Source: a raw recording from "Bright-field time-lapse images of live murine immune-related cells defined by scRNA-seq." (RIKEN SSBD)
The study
The depositors filmed single live mouse cells, then isolated each with an automated cell picker and profiled it by single-cell RNA sequencing, which gave its type. One set covers three cell lines (T cell, leukemia, hematopoietic progenitor), the other primary blood mononuclear cells (CD4+ T, CD8+ T and B cells).

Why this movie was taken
It is one of many recordings in a collection pairing a cell's bright-field images with its sequenced type; it was not chosen for a particular event. This cell was assigned to the leukemia line; the three lines were imaged as a mixture (inferred from the file name). No treatment, stimulus or control is recorded; medium, temperature and substrate are unknown. Greyscale transmitted light, Nikon Ti2-E, 20x objective, one focal plane, no reporter: brightness is optical contrast and depends on focus. 30 frames, 1 min apart, 0 to 29 min. The field is a 32 x 32 µm crop, enlarged 4x (0.08 µm per pixel as shown), with fixed contrast and no frames dropped or averaged. The crop appears to be re-centred on the cell in each frame (inferred), so travel across the dish cannot be read.

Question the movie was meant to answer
What do the outline, size and internal texture of this cell look like over 29 min, and do they change?

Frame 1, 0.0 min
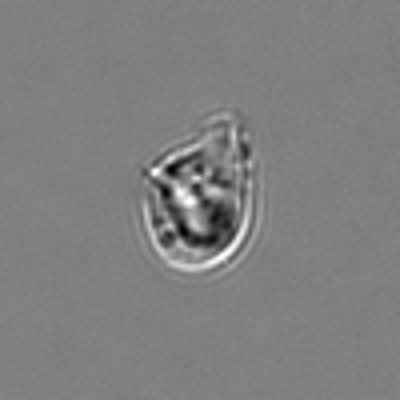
This is a single mouse leukemia-line cell, a blood-lineage cell that in culture typically floats or sticks only loosely. In such cells a large nucleus fills much of the interior, with mitochondria, vesicles and granules packed into the remaining cytoplasm. Under the membrane, an actin-myosin cortex sets the shape: even tension rounds the cell, whereas local actin polymerisation or cortical weakening pushes out lamellae or blebs. The recording asks how stable that outline and internal texture are over 29 min without a recorded stimulus, so that appearance can be paired with the cell's transcriptome.

The cell starts out asymmetric, about 9 µm wide and 12–13 µm long. One end is a smooth, rounded dome, suggesting an evenly tensed cortex; the opposite end tapers into a paler, fairly featureless projection, probably an organelle-poor protrusion, and a sharp corner juts from one flank, perhaps a fold or a point of attachment. A continuous, crisp edge argues for an intact membrane. Strong contrast in the body marks dense contents, with a small round body near the dome that could be a vesicle or lipid droplet; the nucleus cannot be outlined with confidence. Whether the cell is crawling, or merely deformed, one frame cannot tell.

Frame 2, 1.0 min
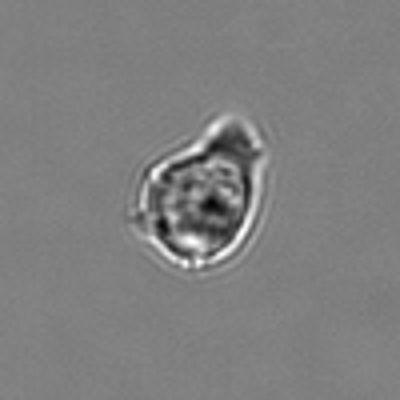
The cell is actively reshaping its cortex: within a minute its body has rounded while the end opposite the dome has become a distinct cap, about 4 µm wide, set off by a shallow waist. Length has barely changed, but the filled-out flanks make the projected area roughly a tenth larger. Contents spreading into the focal plane, or a slight tilt, would do this more simply than swelling. The cap stays smooth while granular contents fill the body, which supports the earlier reading of an organelle-poor protrusion. Actin polymerisation could fill it with a meshwork that excludes organelles, or cytoplasm could be pressed into a bleb where the cortex is weak; one-minute sampling cannot separate these.

The sharp flank corner has blunted, favouring a transient fold or a released contact over a lasting anchor. Lower on that flank a micron-sized bump has appeared, probably a small bleb or ruffle, and the dome now carries a tiny notch. The interior pattern is also rearranged, through organelle movement, cell rotation or a focus shift; the cap's darker look may likewise be partly focus.

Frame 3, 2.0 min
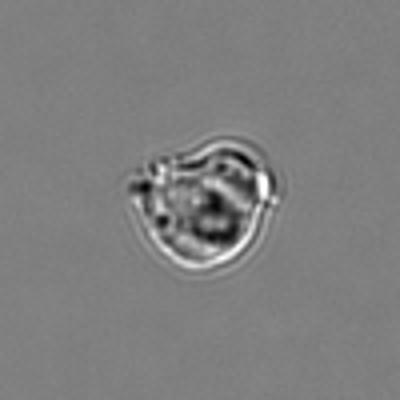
The cell is pulling its cap back into the body while its cortex becomes active at the sides. Within a minute the distinct cap has flattened into a broad, low bulge, shortening the cell from about 12.5 to 10 µm and spreading it to nearly 12 µm across, side projections included. In other cells, a bleb retracts over about this time once actin and myosin reassemble beneath its membrane; a collapsing actin-filled lamella would look similar. Granular structures now lie inside the bulge, so the organelle-poor zone has narrowed.

The flank that carried the bump now bears a ragged cluster of micron-sized projections near its shoulder, probably small blebs or ruffles, and a small knob sits where the bulge meets the opposite side. The dome has smoothed over its notch, showing that the notch was transient. The dark central mass and the spot near the flank keep roughly their places, which argues against whole-cell rotation, although the cap tilting out of focus could exaggerate the shortening.

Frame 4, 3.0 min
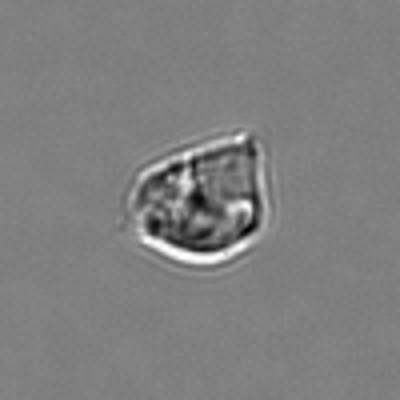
The cell is remodelling its cortex from a curved to an angular, taut-looking outline. The ragged projections on the flank have been reabsorbed within a minute, leaving a smooth edge, so they were short-lived surface protrusions rather than fragments of a failing membrane. The end with the bulge is now drawn into a sharp corner, with nearly straight edges running away from it on both sides, and the dome has flattened. Projected area looks roughly unchanged, which favours redistribution over swelling or shrinkage.

Beneath the corner lies a finely textured, organelle-poor wedge some 4–5 µm across, while coarse contents remain in the rest of the cell. Straight edges and a point fit an actin-supported lamella, or membrane pulled between contact points, better than a pressure-filled bleb, which would be rounded. The cap's retraction was therefore only one phase of repeated protrusion at this end. The dark spot near the flank persists, arguing against a large rotation, though tilt or focus may contribute.

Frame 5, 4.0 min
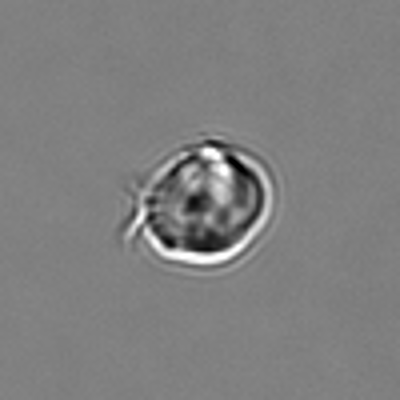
The cell has withdrawn its pointed end and rounded up, as expected if cortical actin-myosin tension has become more even or a contact holding the corner has let go. Within a minute the corner and its straight edges have given way to a nearly circular body about 10 µm across, with little change in projected area. Losing the point so quickly shows that the protrusion was not a stable leading edge. The finely textured wedge has gone too, and coarser contents now reach that side, consistent with cytoplasm refilling it, though tilt or focus could contribute.

Cortical activity has not stopped. The flank that was ragged at 2 min now sends out a thin, straight process about 3 µm long, with a fainter one beside it. These could be filopodia, a thin ruffle seen edge-on, or retraction fibres left by a loose contact. A small fold or bleb probably sits at the end where the wedge was. The central dark mass stays in place.

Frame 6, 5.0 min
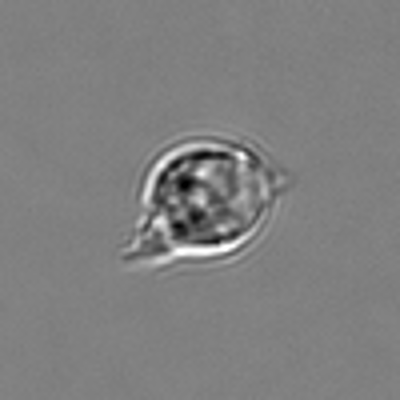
The cell has broken its brief near-round state by building a broad protrusion on the flank that carried the thin process. Within a minute that process has been replaced by a tapering wedge about 4 µm wide at its base and 4 µm long, while the main body stays roughly 10 by 9 µm. The wedge is paler than the body and coarse granules stop at its base, as expected if an actin meshwork fills it and excludes organelles. This favours a thin sheet or ruffle, possibly seen edge-on at 4 min, over separate filopodia or simple retraction fibres; a tail drawn out from a loose contact remains possible.

Roughly opposite, the cell bears a faint micron-sized projection, probably a small ruffle or bleb, so it has regained a long axis, but its front and rear cannot be assigned. Several dark bodies now lie on the wedge side of the interior and the far side is paler. The central dark mass is no longer clearly traceable, through organelle movement, tilt or focus.

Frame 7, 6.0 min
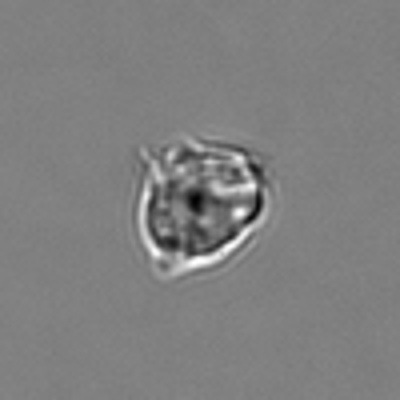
The cell has drawn in most of its wedge and shifted its surface activity to cortex that was smooth a minute ago. Only a blunt nub, 1.5–2 µm across, remains near the wedge's former site, while the neighbouring arc of the body has become a ragged patch 3–4 µm wide, edged by a thin spike and small folds. This fits actin-driven ruffling at a new site as the old protrusion collapses. Rotation carrying the wedge round to this position cannot be excluded, since no internal landmark is securely tracked.

The small projection opposite the wedge has gone, and the edges there have straightened into an angular outline. Just inside that side, a new bar about 3 µm long may be a membrane fold or the border of an overlapping ruffle. A single dark body now dominates near the centre instead of several on the wedge side, through organelle movement, tilt or focus. Projected size is roughly unchanged. Protrusions are still forming and vanishing within a minute or two, with no lasting front.

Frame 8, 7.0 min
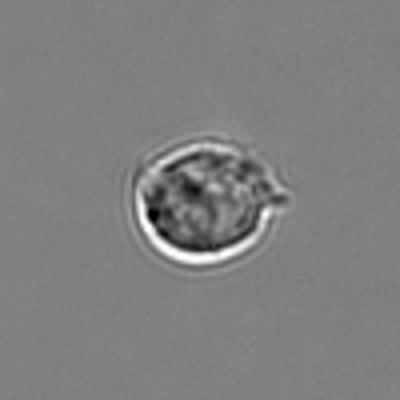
The cell has rounded up again, as it did at 4 min, by drawing in nearly all its surface projections within a minute. The ragged patch with its spike and the blunt nub are both gone, leaving a smooth, curved edge around most of an oval body about 10–11 by 9–10 µm. Even cortical actin-myosin tension, or release of loose contacts, could produce this. With projected size nearly unchanged, the membrane was probably folded back or absorbed rather than lost.

One site escapes the rounding: on the side that held the bar, the body tapers to a stubby projection 1–2 µm long. The bar has gone, so the projection may be what remains of a collapsing ruffle, or a new bleb or small contact. Granules reach almost to its base, unlike the organelle-poor wedges earlier. A dark body stays near the centre, which weakly argues against a large rotation, while the surrounding texture has rearranged through organelle movement, tilt or focus.

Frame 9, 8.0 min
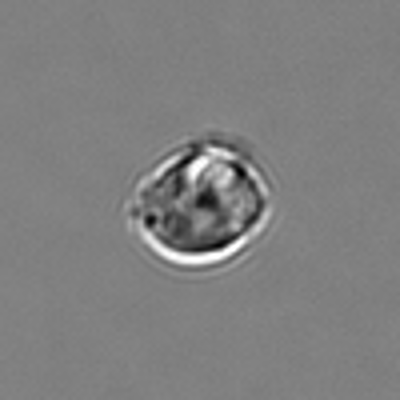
The cell has absorbed its stubby projection within a minute and moved its surface activity to the opposite side, again failing to keep a front. Smooth, gently angled cortex now covers the former site, so the projection was a passing ruffle, bleb or loose contact. Across the cell, the edge has tapered and carries a faint knob about 1 µm wide, probably a new small bleb or ruffle. A dense spot just inside that edge, perhaps a granule or lipid droplet, was in nearly the same place at 7 min, which argues against rotation having carried the old projection there.

A thin, faint band also lies outside the cortex between the two sites, possibly a low ruffle out of focus. Beneath it the interior shows pale, rounded patches 2–3 µm across, which could be vacuoles, folded membrane or organelle-poor cytoplasm, though focus may contribute. The central dark body has shifted by 1–2 µm, if it is the same one. Projected size is little changed, so there is no clear swelling or shrinkage.

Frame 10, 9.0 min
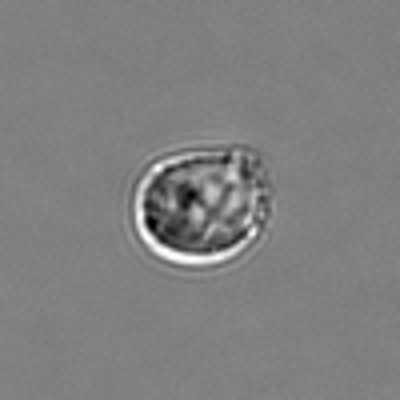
The cell has concentrated its surface activity into one broad zone, giving it a clear two-sided shape. Within a minute it has absorbed the small knob and the tapered edge beneath it into a smooth dome, while the opposite side has grown a ragged crescent about 7 µm along the edge and 1.5–2 µm deep. Its fine, beaded texture fits a folded actin-driven ruffle or a row of tiny blebs. It lies beside the faint band seen at 8 min and overlaps the site of the projection absorbed then, so that band was probably an early or out-of-focus part of the same ruffle.

The dense spot near the dome stays roughly in place, arguing against rotation. The central dark body, if the same, has moved just over 1 µm away from the crescent, and the rounded pale patches have lost their form, making stable vacuoles less likely. The smooth body edge and little-changed size do not suggest cell breakdown. Whether this polarity lasts remains open.

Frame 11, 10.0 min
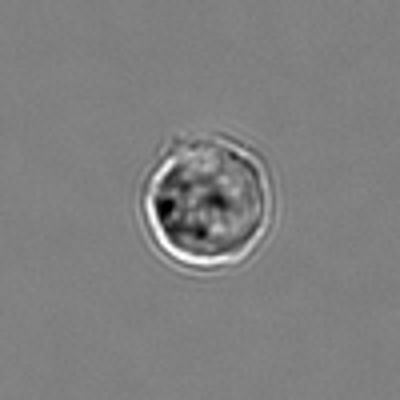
The cell has collapsed its broad ruffled crescent and rounded up for a third time, so the two-sided shape at 9 min was not a lasting polarity. Smooth cortex, slightly flattened in places, now covers the crescent's former side, and the body is a near-circle about 10 µm across with little change in projected area. This fits local actin disassembly followed by more even cortical tension, with surplus membrane folded back into the surface.

Activity has not stopped: about a quarter-turn away, cortex that was smooth a minute ago has become a low, frayed patch roughly 4 µm wide. The finely mottled cytoplasm beneath it is paler, probably a new ruffle or cluster of tiny blebs, partly out of focus. A dense spot stays near the opposite flank from the old crescent; if it is the same one, simple rotation did not carry the crescent round. The central dark body lies about 2 µm nearer the old crescent, reversing its earlier shift, through organelle movement, tilt or focus.

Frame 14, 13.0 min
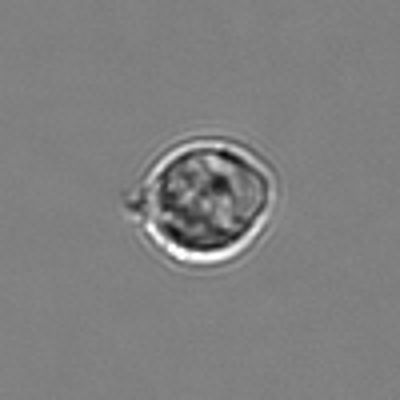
The cell has swept its frayed surface activity into one compact tuft: over three minutes the active site has advanced in one direction while the interior kept its orientation. The roughly 4 µm patch narrowed to a small ragged corner by 11 min, then a knob about 1 µm across on an otherwise nearly circular cell at 12 min. It is now a frayed tuft some 2 µm long, about a fifth of a turn from the original patch, a pace near 2 µm per minute along the edge. Contractile cortical flow could sweep ruffled membrane together this way, though successive new ruffles at neighbouring sites would look similar. The internal pattern, including until 12 min the dense flank spot, roughly holds its orientation, arguing against in-plane rotation of the whole cell.

A small angular bulge on the far flank appeared at 11 min and was gone by 12. Only at 13 min does the side opposite the tuft become a blunt, finely textured, organelle-poor cap, probably a new actin-filled protrusion. The tuft might therefore be a uropod-like rear and the cell may be starting to polarise, but direction of travel is hidden. Little-changed body size argues against swelling.

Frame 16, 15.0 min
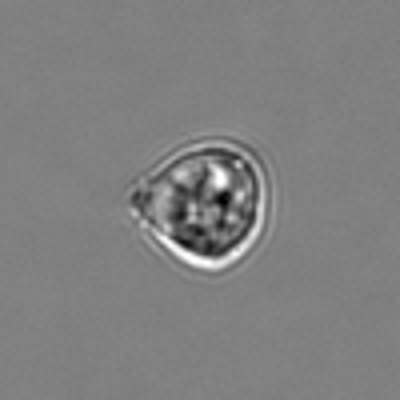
The cell is turning its tuft site into a tapered end, after a minute in which its surface activity was split between several places. At 14 min the tuft had shrunk to a short spike, a rounded knob about 2–2.5 µm across stood farther along the same side, and the smooth cap had been replaced by an angular bulge on the neighbouring shoulder. By 15 min the knob and bulge are gone, and the body, about 11 by 10 µm, narrows like a teardrop to a beaded tip near the old tuft. The knob was probably a bleb that was drawn back, with no loose fragment in view. Because the spike stayed at the tuft's place beside it, the knob is unlikely to be the tuft swung round.

Losing the cap weakens the idea of a lasting front opposite the tuft. The tapered end could be a uropod-like rear, membrane held at a loose contact, or a new protrusion; a pale, granule-poor zone behind its tip keeps the last open. The interior kept its orientation to 14 min, with a dense spot inside the tuft flank. By 15 min it has rearranged so much that rotation or tilt cannot be excluded in that minute. New bright patches around the central dark body may be vacuoles or focus.

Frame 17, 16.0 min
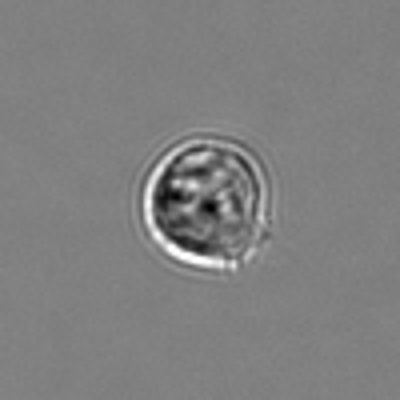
The cell has given up its tapered end and rounded up once more, so that end was neither a lasting uropod-like rear nor a stable new front. Within a minute the beaded tip has been replaced by smooth, evenly curved cortex, and the body is a near-circle about 10 µm across with little change in projected area. Renewed even cortical tension or release of a loose contact would both fit.

Surface activity now sits roughly across the cell, where smooth cortex has become a low, frayed patch 4–5 µm along the edge. The finely textured, granule-poor cytoplasm beneath it suggests a new actin-rich ruffle or a cluster of tiny blebs, although focus may soften this edge. The cell rolling over and carrying the old tip there is also possible: the dark body has moved about 1 µm to lie almost at the centre, where rotation would barely displace it, and the surrounding texture has rearranged. Dense material just inside the old tip's flank, placed much as at 14 min, argues only weakly against it.

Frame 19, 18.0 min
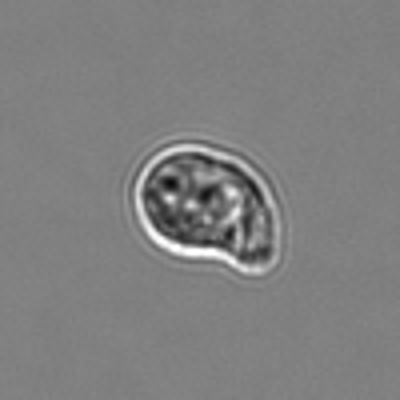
The cell is elongating again, building a broad lobe where its surface was frayed at 16 min. By 17 min the frayed patch had narrowed to a short spike; a minute later that site is a smooth, blunt lobe about 3–4 µm across, set off by a concave flank, giving a comma-shaped cell about 13 µm long. Activity persisting at one place suggests that a ruffle or small blebs preceded the larger protrusion. The smooth, rounded lobe could be a pressure-driven bleb or an actin-filled extension; a one-sided contraction of the flanking cortex might also shape it.

Pale streaks across the base may be a membrane fold or the border between lobe and body, while dark material at its tip shows that the lobe is not uniformly organelle-poor. The opposite end formed a corner at 17 min and then rounded. Two dark bodies end in a similar arrangement to 16 min, weakly arguing against lasting rotation. Projected area has grown by a little under a tenth since 16 min, as expected when a rounded body stretches out in the focal plane, so redistribution remains likelier than swelling.

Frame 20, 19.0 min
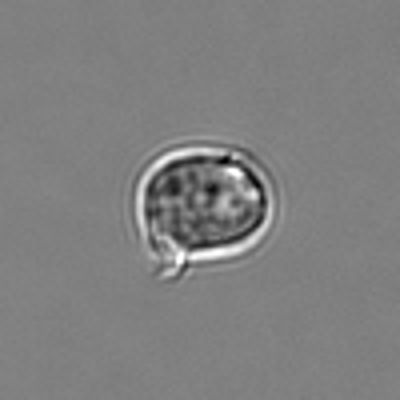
The cell has reabsorbed its lobe within a minute, so what looked like the start of a larger extension was another short-lived protrusion. The comma has become a smooth oval about 11 by 9 µm, with convex cortex where the concave flank was and little change in projected area. Renewed cortical contraction squeezing the lobe's contents back into the body would fit, whether it was a bleb or an actin-filled extension.

About a fifth of a turn away, cortex that was smooth a minute ago now bears a frayed tuft about 3 µm wide, with thin bright folds reaching into the body and a short process projecting outward. This is probably a new ruffle or membrane gathered at a loose contact. The two dark bodies, one well off-centre, keep nearly the same places, which argues against the old lobe having rotated there. On the opposite shoulder, the cell shows a small notch and bright patches just beneath its edge, perhaps membrane folds or vacuoles, though focus may contribute.

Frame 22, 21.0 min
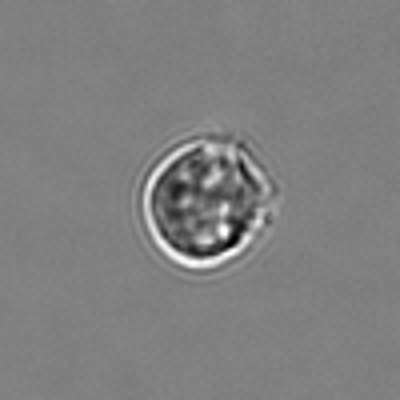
The cell has extended its tufted corner and then withdrawn it, while the opposite shoulder has become active. By 20 min the tuft had widened into a tapering, finely textured wedge with a frayed tip, giving a teardrop about 13 µm long. This favours a ruffle growing into a larger protrusion, though membrane pulled at a loose contact would also taper. A minute later smooth, round cortex covers that site and the body is about 10 µm across, so this end was no more lasting than the earlier ones.

The far shoulder now carries two frayed patches, each 2–3 µm wide, joined by a straight edge that ends in a corner, probably a ruffle or folded membrane with its margin pulled taut. This shoulder was notched at 19 min and had a broken, doubled edge at 20 min, while the wedge was still out, so it was not the old tip rotated round. The off-centre dark body, nearly in place, agrees. New bright patches inside may be vacuoles or focus.

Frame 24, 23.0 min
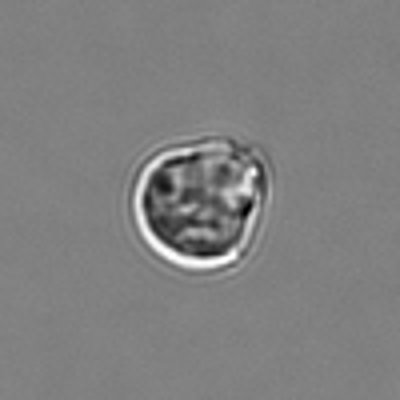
The cell has kept its surface activity on the same shoulder since 19 min, reworking it instead of extending one lasting protrusion. By 22 min the two frayed patches and the straight edge between them had given way to a single pinched corner on an otherwise round body nearly 10 µm across. This is a compact state, with projected area 6–9% below that at 21 min. Contractile cortex drawing folded membrane together would fit, as would replacement by a new ruffle. By 23 min the corner has opened into a broad shoulder, with a low bump and a smooth, shallow bulge either side of a frayed notch, probably small blebs or ruffles. The flank below it has straightened. The projected area has rebounded, about 14% above the 22 min value, so the dip fits brief rounding and respreading, not lost volume.

Bright streaks ran inward from the corner at 22 min, and bright patches now lie under the shoulder, while those near the lower flank at 21 min have lost their form. This suits folded membrane better than stable vacuoles, though focus may contribute. The off-centre dark body moved only about 1 µm outward, arguing against large in-plane rotation.

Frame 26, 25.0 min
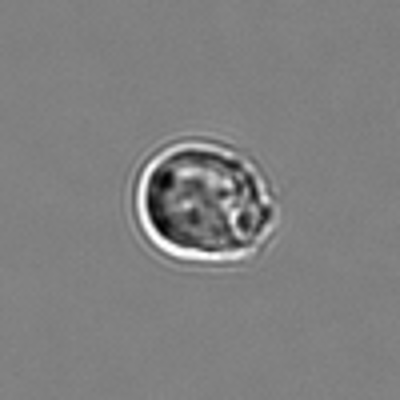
The cell has turned its notched shoulder into a broad protrusion and largely withdrawn it again, while keeping surface activity on that side. By 24 min the shoulder had become a blunt, finely textured wedge with nearly straight flanks and an indistinct tip, as expected of an actin-supported sheet or membrane pulled at a loose contact. By 25 min the body has rounded to a smooth oval about 11 by 9.5 µm, and only a small pinched corner remains. From notch to tip to corner, activity has travelled about a sixth of a turn along the edge, while the off-centre dark body near the opposite flank stayed put. Contractile cortical flow or successive neighbouring ruffles therefore fit better than whole-cell rotation.

Just inside the corner, the cell now shows a bright-rimmed, dark-centred ring about 2 µm across. It could be a macropinosome closed off by a collapsing ruffle, but a membrane fold, overlapping bleb or focus effect is equally plausible unless it persists.

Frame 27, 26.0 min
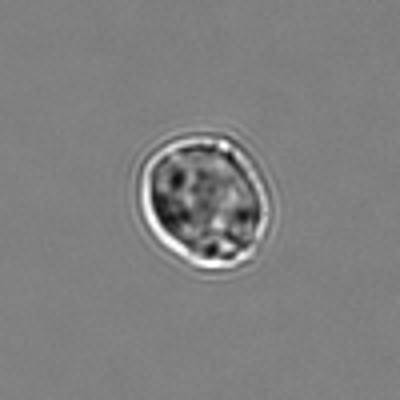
The cell has finished drawing in its pinched corner and rounded off, so the protrusion that began on this shoulder has ended without leaving a stable front. Smooth, convex cortex now covers the corner's site on an oval body about 11 by 9 µm, with its long axis turned towards a blunt pole beside that site. Little-changed projected size fits redistribution under renewed cortical tension or release of a loose contact.

A shallow crease about a tenth of a turn along the edge borders this pole, perhaps the corner's last fold or the base of a new low bulge. The bright-rimmed ring has lost its form, which weakens the macropinosome idea. A dark spot lies near its former centre, while another, with bright patches beside it, has appeared at the blunt pole. A vesicle could have moved or lost focus, but unfolding membrane fits at least as well. The off-centre dark body has shifted inward by only about 1 µm, arguing against large in-plane rotation.

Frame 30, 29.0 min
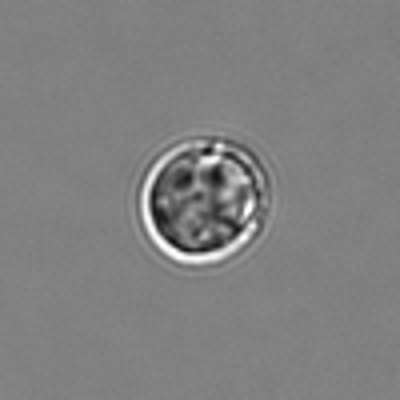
The cell has held its oval shape for a minute, pushed out a knob and pulled it back, ending as a near-circle about 10 µm across. At 27 min it was still oval with straightened flanks and no longer than at 26 min. By 28 min its blunt pole had rounded, and on the far side from it a knob about 3.5 µm wide and up to 2 µm high had appeared, pale and granule-poor. A bleb pushed out by cortical pressure would fit; an actin-filled ruffle remains possible. A minute later only a dark spot and bright patch lie under smooth cortex there, probably folded membrane. A small notch by the old pole at 28 min has given way to a longer doubled edge on the neighbouring flank, so surface activity continues.

One dark body has shifted less than 1 µm since 26 min while another, if the same, has moved about 4 µm, stepwise along the far flank and then inward towards it, favouring organelle movement or tilt over in-plane rotation. The first looked clearly ringed at 27 min only, so the ring seen at 25 min may likewise be focus.

Over 29 min the outline and texture changed every minute, yet projected size stayed steady and no front lasted.

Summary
This leukemia-line cell keeps a steady size while its surface is continually remodelled. The likely machinery is a contractile actin-myosin cortex that rounds the cell, opposed by local actin polymerisation or cortical weakening that pushes out ruffles, lamellae or blebs; no reporter shows these directly. The cell began elongated (0 min), formed a cap (1 min) and a pointed end (3 min), then rounded up (4 min). A granule-poor wedge followed at 5 min and was mostly withdrawn by 6 min. A ragged crescent at 9 min collapsed by 10 min; a frayed patch then moved along the edge and gathered into a tuft by 13 min. A beaded, tapered end at 15 min was gone by 16 min, and a broad lobe at 18 min was reabsorbed by 19 min. A tuft at 19 min grew into a wedge at 20 min and was withdrawn by 21 min. From 19 to 25 min, activity also persisted around one shoulder, ending as smooth cortex at 26 min. A last knob appeared at 28 min, and the cell finished nearly round, with a doubled edge on one flank.

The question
The outline alternates between near-circles about 10 µm across (4, 10, 12, 16, 21–22, 29 min) and tapered or lobed shapes up to about 13 µm long (0, 5, 18, 20 min). Projected area varies by only about 4% (standard deviation) with no trend; it tends to be larger in stretched shapes and smallest when the cell is roundest (22 min), as expected if the body flattens and rounds. The interior is coarse and granular, with a few dark bodies and shifting bright patches, and several protrusions look paler and granule-poor. Its pattern is partly retained from one minute to the next but much of the resemblance is gone within 5–8 min. The movie answers clearly for outline and projected size; volume is not measured. It answers only partly for texture, because one focal plane cannot separate organelle movement from tilt or focus, and the nucleus is never securely outlined. Crawling cannot be judged in a re-centred crop. A second leukemia-line cell of similar size, from the same plate, also changed outline every minute, while one T-line and one progenitor-line cell kept smoother edges; single cells cannot show a line difference.

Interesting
1. The cell rounds up repeatedly, at irregular intervals of about 2–7 min. This could reflect an excitable cortex or irregular release of loose contacts. I am confident of the recurrence, not of a rhythm: contraction pulses in other cells repeat every 60–200 s (PMC8982894), too fast to resolve at one frame a minute. Filming an actin and a myosin reporter every few seconds, with and without myosin inhibition, would test it.

2. Surface activity sometimes travels. It moved about a fifth of a turn from 10 to 13 min, and about a sixth of a turn the other way from 23 to 25 min, some 2–3 µm per minute, while the interior kept its orientation. Cortical flow, a travelling wave or successive neighbouring ruffles would fit. One shoulder also stays active from 19 to 25 min, perhaps weak polarity or a local contact. An off-centre dark body, if the same throughout, keeps nearly the same bearing from 17 to 29 min, which argues against in-plane rotation then; tilting is not excluded, and rotation is unresolved around 15–16 min. Confidence is moderate for the travel and low for polarity. Uncropped tracking, a polarity marker and interference reflection imaging of contacts would separate these.

3. Bright patches and streaks often lie beneath active or just-withdrawn sites (19, 23, 29 min), and a ring appeared briefly at 25 min. Folded surplus membrane seems likeliest, since other cells that round up rapidly store excess surface in bleb-like protrusions (PMC4807848); macropinocytosis is possible but weakly supported. Three-dimensional imaging with a membrane dye and fluorescent dextran would show whether vesicles close and take up fluid.

